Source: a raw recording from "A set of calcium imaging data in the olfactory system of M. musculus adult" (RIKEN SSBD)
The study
The authors use two-photon GCaMP imaging in living mice, from sensory neurons to mitral/tufted (M/T) cells of the olfactory bulb, to compare activity during nasal airflow and during odors at several dilutions.

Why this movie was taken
It is one trial of a concentration series that includes amyl acetate, ethyl hexanoate and blank trials. The mouse is tracheotomized, with artificial sniffing at one cycle per 0.6 s (inferred). The indicator is GCaMP3 (brighter when calcium rises), in M/T cells, probably their dendrites in glomeruli (inferred). The odor, ethyl hexanoate 1:2700, is read from the file label. Stimulus times are not recorded; onset at about 55 s is inferred from sampled trials of the series, and the end of the odor is not given. Both panels show the same 509 x 24 µm strip, 0.66 µm per pixel. Top: fluorescence in gray. Bottom: dF/F against the mean of 48-53 s (black no change, red to yellow to white increase, blue to cyan decrease), blurred by 4 µm, detector offset not subtracted. Each of 207 frames averages 3 scans, 0.106 s apart, covering 48.0 to 69.8 s of a 73 s recording. Motion and bleaching are not corrected. The trial was not chosen for its content and may be uneventful.

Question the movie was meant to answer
Does fluorescence in the strip change around the inferred odor time or with the sniff cycle, and if so where, when and in which direction?

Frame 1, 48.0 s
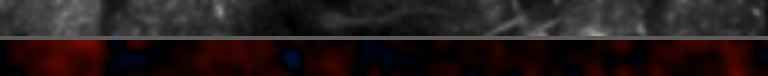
The strip probably crosses several glomeruli of the olfactory bulb, where mitral and tufted (M/T) cells spread their apical dendritic tufts. In a glomerulus, axons of sensory neurons sharing one odorant receptor release glutamate onto those tufts, while periglomerular and short-axon cells shape the input, largely by inhibition. GCaMP3 in the M/T cells reports the calcium that follows synaptic drive and spiking. It is known from other work that airflow alone can activate some sensory neurons, so M/T calcium may follow the sniff cycle before any odor arrives. Ethyl hexanoate should then excite some glomeruli and perhaps suppress others.

Finely textured neuropil fills both ends of the strip, with dark gaps that probably separate glomeruli, and thin processes, likely dendrites, cross the dimmer middle and the region to its right.

About 7 s before the inferred onset, the M/T cells appear to be in their resting state. Calcium signal sits slightly above the 48-53 s mean in the patch at the left end, which stops sharply at a dark gap, and more weakly toward the right end. That border suggests a glomerulus-wide fluctuation, perhaps an airflow-driven phase of the sniff, but a single frame cannot separate this from early bleaching or noise.

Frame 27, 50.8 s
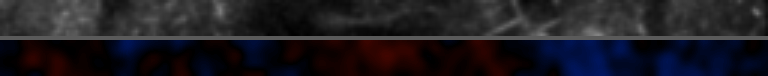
The M/T cells have no odor response yet, but airflow already seems to drive them: calcium signal rises and falls throughout the strip once per sniff, with left-end peaks near 48.4, 49.1, 49.7 and 50.2 s. Even without odor, moving air activates sensory neurons, partly through mechanosensation (PMC7378796), so each cycle probably brings a small pulse of glutamate onto the tufts. Nothing sustained is added, as expected about 4 s before the inferred onset. The raised left end at 48.0 s was probably one phase of this cycle.

The tuft regions do not peak together. The dim middle leads, the left end follows by about 50 ms, the neuropil beyond the left gap and the right end by 80-100 ms, and the neuropil between the crossing dendrites and the right-hand gap comes last, about 150 ms after the middle. Sideways movement with the sniff is under 0.1 µm, and brain movement would not easily give each region its own phase. Airflow input therefore probably reaches different glomeruli at different times, although a small focus change could contribute. The dim middle cycles strongly, so it probably contains sparse or slightly out-of-focus M/T neuropil.

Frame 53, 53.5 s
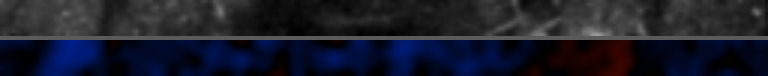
The M/T cells stay at rest apart from the airflow rhythm, which continues at one cycle per 0.6 s in every tuft region about 1.5 s before the inferred odor onset. The neuropil between the crossing dendrites and the right-hand gap keeps its own timing: it peaks near 51.6, 52.1, 52.8 and 53.4 s, roughly 80 ms after the neuropil beyond the left gap and 150 ms after the dim middle. That lag explains why it is still raised at 51.7 and 53.5 s, when most of the strip has already fallen below the mean.

A steady glomerulus-specific delay is what airflow input would produce if sensory neurons carrying different receptors respond at different moments of the sniff, or if local inhibition delays some tufts. Movement of the whole brain would shift all regions at once, so it is a poor explanation for the delay, though it could add to the shared part of the swings. The 52.1 s peak in this region is the largest so far, but the next cycles are smaller and no sustained response develops.

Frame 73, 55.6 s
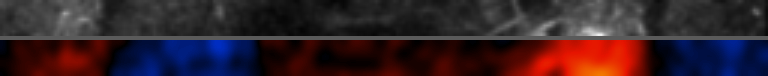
One tuft region has now switched from rest to strong excitation, probably the first M/T response to ethyl hexanoate. Until 55.4 s every region only follows the airflow rhythm. By 55.6 s calcium has jumped in the neuropil between the crossing dendrites and the right-hand gap, far beyond any earlier swing. The rise stops sharply at the gap and fades across the dendrites on the other side, as expected if sensory axons of one receptor type release glutamate onto one glomerulus's tufts. Its speed, about 0.2 s, fits the first odor-laden sniff after the inferred onset near 55 s. The same region stays unexcited at this time in a companion blank trial, which favors an odor effect.

The left end and parts of the dim middle rise weakly. These regions rise more strongly in the blank, so air switching or another non-odor stimulus could be enough to drive them. The neuropil beyond the left gap and the right end are low at 55.6 s, just when their next airflow peak is due. One peak is missing, so their rhythmic input has been withheld or opposed, perhaps by inhibition between glomeruli or by less sensory glutamate.

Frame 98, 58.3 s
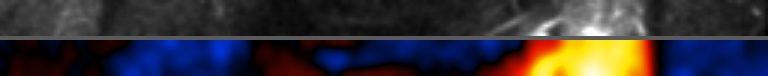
The excited tufts build up to a sustained response in separate bursts, one per sniff, as odor-driven sensory axons repeatedly release glutamate. Calcium peaks near 55.7, 56.3, 56.8, 57.4 and 58.1 s, each of the first four higher than the last, and falls only partly between them. Recurrent excitation among the tufts and incomplete GCaMP3 decay between sniffs could add up this way. The lower signal at 58.3 s is the trough between two bursts, so it gives no evidence of adaptation. The bursts come about 130 ms earlier in the sniff cycle than this glomerulus's airflow peaks did before odor. In other work, excited mitral cells also advance their phase (PMC7378796). The thick process beside the patch brightens too and may belong to the same cells.

The left end also rises in sniff-locked steps, highest at 56.3 and 56.9 s, and sinks back toward baseline by 58.3 s. A larger left-end rise occurs in the blank trial, so poor odor binding need not explain it.

The neuropil beyond the left gap and the right end stay below baseline, and their airflow rhythm shrinks to about a third and a fifth of its earlier size. In other work, suppressed M/T calcium usually accompanies suppressed glutamate input (PMC8059884), so weaker sensory release is as plausible as direct lateral inhibition.

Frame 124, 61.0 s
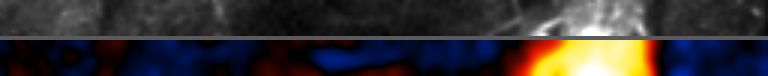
The tufts of the excited glomerulus hold a steady, strongly active state about 6 s after the inferred odor onset, with one calcium burst per sniff. Bursts near 58.6, 59.2, 59.9, 60.4 and 61.0 s reach nearly the same height, and between them the signal drops by about a third. Sensory axons therefore probably keep releasing glutamate at each sniff, while GCaMP3 decays too slowly to return to baseline. The even height argues against strong receptor adaptation or growing feedback inhibition over these 3 s.

The left end returns to its airflow rhythm around or slightly below baseline, without a renewed sustained response. The neuropil beyond the left gap is still below baseline, but its rhythm grows back to more than half its pre-odor size; the right end recovers less. Partial recovery while the main glomerulus remains fully active suggests that the suppression itself weakens or adapts, and is not set simply by how strongly this one glomerulus is excited.

The dim middle also cycles, about 70 ms ahead of the excited tufts, so its dip at 60.1 s is one trough of its own sniff rhythm and need not mean brain movement.

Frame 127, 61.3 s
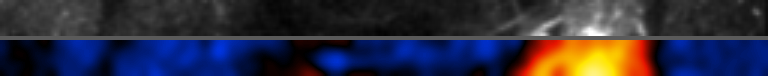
The excited tufts lose some calcium signal over about half a sniff but stay far above rest, as expected if sensory glutamate release pauses between odor-laden sniffs while GCaMP3 decays slowly. The fall from 61.0 to 61.3 s covers the whole glomerulus, with the core remaining highest. It is the ordinary trough between two bursts, although the signal goes slightly lower than in the preceding troughs, which may be the first sign that the drive is weakening.

The left end, the neuropil beyond its gap and the right end drop further below baseline at the same time, because the airflow rhythm in these regions also reaches its low phase between sniffs. A shared pause in airflow-driven input is enough to explain this. Because excited and unexcited regions fall together, this particular drop says little about lateral inhibition from the active glomerulus.

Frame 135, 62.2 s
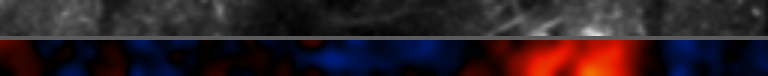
The excited tufts get one more burst of calcium, then lose most of their signal, probably because odor-driven sensory input has ended. Calcium peaks across the glomerulus near 61.7 s, one sniff after the 61.0 s burst but clearly lower than the preceding ones. It then falls steadily, by a similar amount every 0.1 s until about 62.1 s and somewhat more slowly at 62.2 s, passing well below every trough of the plateau. So smooth a fall fits calcium clearance and GCaMP3 decay after drive stops.

The left end, the neuropil beyond its gap and the right end also cycle, with a low near 61.9-62.0 s. By 62.2 s the neuropil beyond the gap is back at baseline and the right end nearly so, higher than at any sniff peak since the odor response began. An airflow-driven sniff without odor, with the suppression lifted, would do this, and the opposite change in the excited tufts argues against brain movement. Lateral inhibition that ends with the main response and sensory release that recovers when odor leaves are both possible causes.

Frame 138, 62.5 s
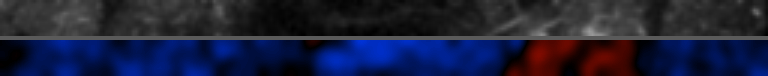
The excited tufts come close to rest, as expected if ethyl hexanoate input has ended and calcium is being cleared from the dendrites. Their signal falls at each step from 62.2 to 62.5 s, until only weak patches stay above baseline. The burst due about 0.6 s after the 61.7 s peak does not arrive, which favors odor offset over a single weak cycle.

The other regions meanwhile show an airflow cycle. The neuropil beyond the left gap and the right end peak near baseline at 62.3 s, then drop below it by 62.5 s, in step with lows near 61.3, 61.9 and 62.5 s. Their peak is nearly back to its pre-odor height, so their rhythmic input has returned just as the main response ends. This fits release from lateral inhibition or recovered sensory release, and the fall at 62.5 s, being the next low phase of the sniff, does not count against either.

The dim middle drops most, below its pre-odor lows. It drops below its resting level at about this time in the blank trial too, so its fall is not a sign of odor inhibition, and a focus shift is not needed to explain it.

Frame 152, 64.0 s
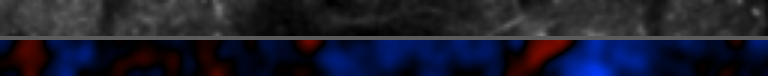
The formerly excited tufts have dropped below their pre-odor level and nearly lost their airflow rhythm, which strengthens the case for odor offset. The glomerulus reaches baseline by about 62.6 s, is below it by 63.0 s and lowest near 63.8 s, with no burst over the next sniffs. Its sniff-to-sniff swing is only about a quarter of its pre-odor size. The tufts may be inhibited after the odor by periglomerular or granule cells, or their sensory terminals may release less glutamate, for instance after adaptation. Sideways drift of the tissue is only 0.3 µm or less, so it is unlikely to cause the undershoot.

An oblique band alongside the crossing dendrites stays raised. It also responds to amyl acetate, mostly without excitation of this glomerulus, and stays high afterwards in companion trials, so it is probably a neighboring piece of neuropil or a thick process with its own slow calcium; a small change of depth cannot be excluded.

The neuropil beyond the left gap returns to nearly full rhythm, with peaks at baseline at 62.9 s and above it at 63.5 s, and lows near 62.5, 63.1 and 63.8 s. The airflow drive therefore continues without odor, and its return argues against bleaching alone.

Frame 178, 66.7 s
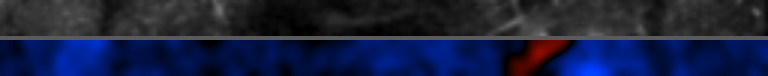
The formerly excited tufts stay below their pre-odor level, about 4 s after their last burst, with no new odor-like response and almost no airflow rhythm. The neuropil on both sides of the left gap keeps cycling once per sniff, with peaks near 64.6, 65.3, 65.8 and 66.4 s, and around 65.8 s it rises above baseline while this glomerulus stays low. Uniform bleaching or a strip-wide focus change cannot explain that difference. Lasting inhibition or reduced sensory transmitter release remains possible. A different glomerulus shows the same undershoot with a lost rhythm after strong excitation by amyl acetate in companion trials, so this may be a general after-effect of strong drive.

The oblique band by the crossing dendrites persists to 66.7 s without steady decay. Simple calcium clearance is therefore unlikely, and continued weak activity in a separate piece of neuropil or process fits better; a small depth shift is still possible.

The dim middle, lowest around 64 s, climbs slowly back toward its pre-odor level while it continues to lead the other regions in each sniff. Its own after-response is therefore recovering, on a slower time course than the airflow rhythm.

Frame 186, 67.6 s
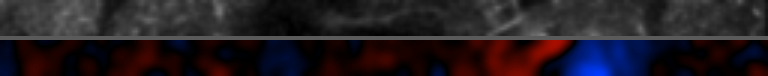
The M/T cells outside the formerly excited glomerulus go through more than one cycle of the airflow rhythm, with no sign of renewed odor drive. Calcium signal is low at 66.7 s, peaks near 67.1 s, is low again at 67.3-67.4 s and recovers by 67.6 s, so lows and highs both repeat about 0.6 s apart. As before the odor, the dim middle rises first and the left end, the neuropil beyond its gap and the right end follow in turn, within about 75 ms. The return of the same order suggests that each region again receives its usual airflow-timed input, since shared brain movement would not keep such delays. At 67.0 s the left-end tufts remain below baseline while the neuropil beyond their gap rises above it, so their mean levels also differ.

The formerly excited tufts barely join in: their core stays well below the pre-odor level, about 6 s after the last burst, and their swing is a quarter of what it was. Lasting inhibition or weakened sensory release could silence them in this way, whereas a displaced dendrite would not remove the rhythm from a whole glomerulus.

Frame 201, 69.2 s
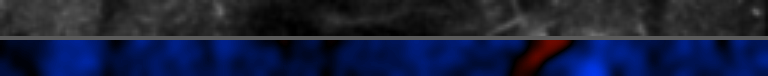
The M/T cells stay in their post-odor state while the airflow rhythm continues at close to its pre-odor strength in most regions. Calcium signal is low near 68.0, 68.5 and 69.2 s and recovers between these times, keeping the 0.6 s spacing. The recoveries do not weaken over these cycles in the neuropil beyond the left gap, which suggests that airflow drive to these tufts is stable again.

The regions recover at different moments and to different levels. At 68.3 s the neuropil beyond the left gap is clearly above baseline, while the tufts on the other side of the gap are already falling and the dim middle, which peaked first, is back near baseline; a weaker version of this split returns at 69.0 s. Airflow-driven input timed differently for each glomerulus explains this, and a tilt in focus is not needed.

The formerly excited core stays low throughout, about 7.5 s after its last burst, with a swing about a third of its pre-odor size. Lasting inhibition or reduced sensory release remains possible. The oblique band beside it remains raised, probably from separate neuropil or a process with its own activity.

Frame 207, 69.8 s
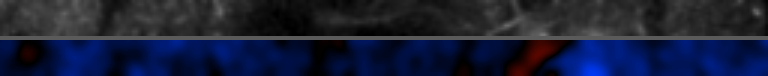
The M/T cells complete one more airflow-paced cycle, and the formerly excited glomerulus again stays mostly out of it. Calcium signal is low almost everywhere at 69.2 s, rises across most other regions by 69.4 s and is low again by 69.7 s, close to the 0.6 s rhythm. The dim middle falls back by 69.5 s, while the neuropil beyond the left gap is then at its highest and stays partly raised at 69.6 s. This lag is the same glomerulus-specific delay seen at rest before the odor, so sensory input timed to the sniff, reported through slow GCaMP3, is a better explanation than sniff-linked movement.

About 8 s after its last burst, the formerly excited glomerulus remains below its pre-odor level up to its right-hand gap, even when the right end reaches baseline. A glomerulus-specific lasting inhibition or reduced sensory release fits both this border and the nearly missing rhythm. The oblique band is still raised beside it, but it probably reflects a neighboring piece of neuropil or process, and tissue drift is too small to account for the whole undershoot.

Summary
In each glomerulus, sensory axons sharing one receptor excite M/T tufts, while local interneurons restrain them. From 48.0 to 55.4 s the tufts follow the airflow, with one small calcium cycle per 0.6 s sniff and a fixed delay of up to 150 ms between regions. By 55.6 s calcium jumps in one region about 72 µm wide, near the median glomerulus diameter of 78 µm (PMC12686850), probably on the first sniff of ethyl hexanoate. About eleven sniff-locked bursts follow, building up to 57.4 s and holding steady until a last, lower burst at 61.7 s. The neuropil beyond the left gap and the right end lose most of their airflow rhythm as this response starts, and regain it when it ends. The left end rises briefly, as it also does in a blank trial. The excited tufts fall to baseline by about 62.6 s and then stay below their pre-odor level, almost without rhythm, to 69.8 s, while airflow cycles continue elsewhere.

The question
Yes, in both respects. Near the inferred odor time one glomerulus-sized region rises strongly (55.5-62.5 s), and it is not excited at odor onset in the blank, so the odor is the likely cause. The neuropil beyond the left gap and the right end decrease. The left end and parts of the dim middle rise too, but the left end and middle rise more in the blank, so this is not evidence for ethyl hexanoate. Fluorescence also follows the sniff cycle throughout, at 0.60 s. Region-specific phases that repeat across five trials, with sideways sniff movement under 0.1 µm, favor airflow-driven activity over brain movement, although depth changes were not measured. Odor and sniff times are unrecorded, and each condition is a single trial.

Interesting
1. The excited glomerulus stays below its pre-odor level for about 7 s (63.0-69.8 s), and its airflow rhythm drops to about a quarter to a third. Another glomerulus does the same after strong excitation by amyl acetate. This could be lasting inhibition or reduced sensory release. Confidence in the effect is moderate to good, in the cause low. Imaging sensory axons and tufts together, then GABA receptor blockers, would test it.

2. The neuropil beyond the left gap and the right end miss their airflow peak on the very sniff that excites the main glomerulus. Their rhythm shrinks to about a third and a fifth, then partly recovers before the odor response ends. This could be lateral inhibition, or odor reducing sensory glutamate, which usually accompanies M/T suppression in other work (PMC8059884). Glutamate imaging while silencing short-axon cells could separate these.

3. In the excited glomerulus, odor moves the calcium peak about 130 ms earlier in the sniff than airflow alone. Odor could recruit the tufts earlier in the sniff, or stronger drive could simply advance firing. I am fairly sure of the shift, though GCaMP3 kinetics blur its size. A dilution series with recorded sniff times would help.

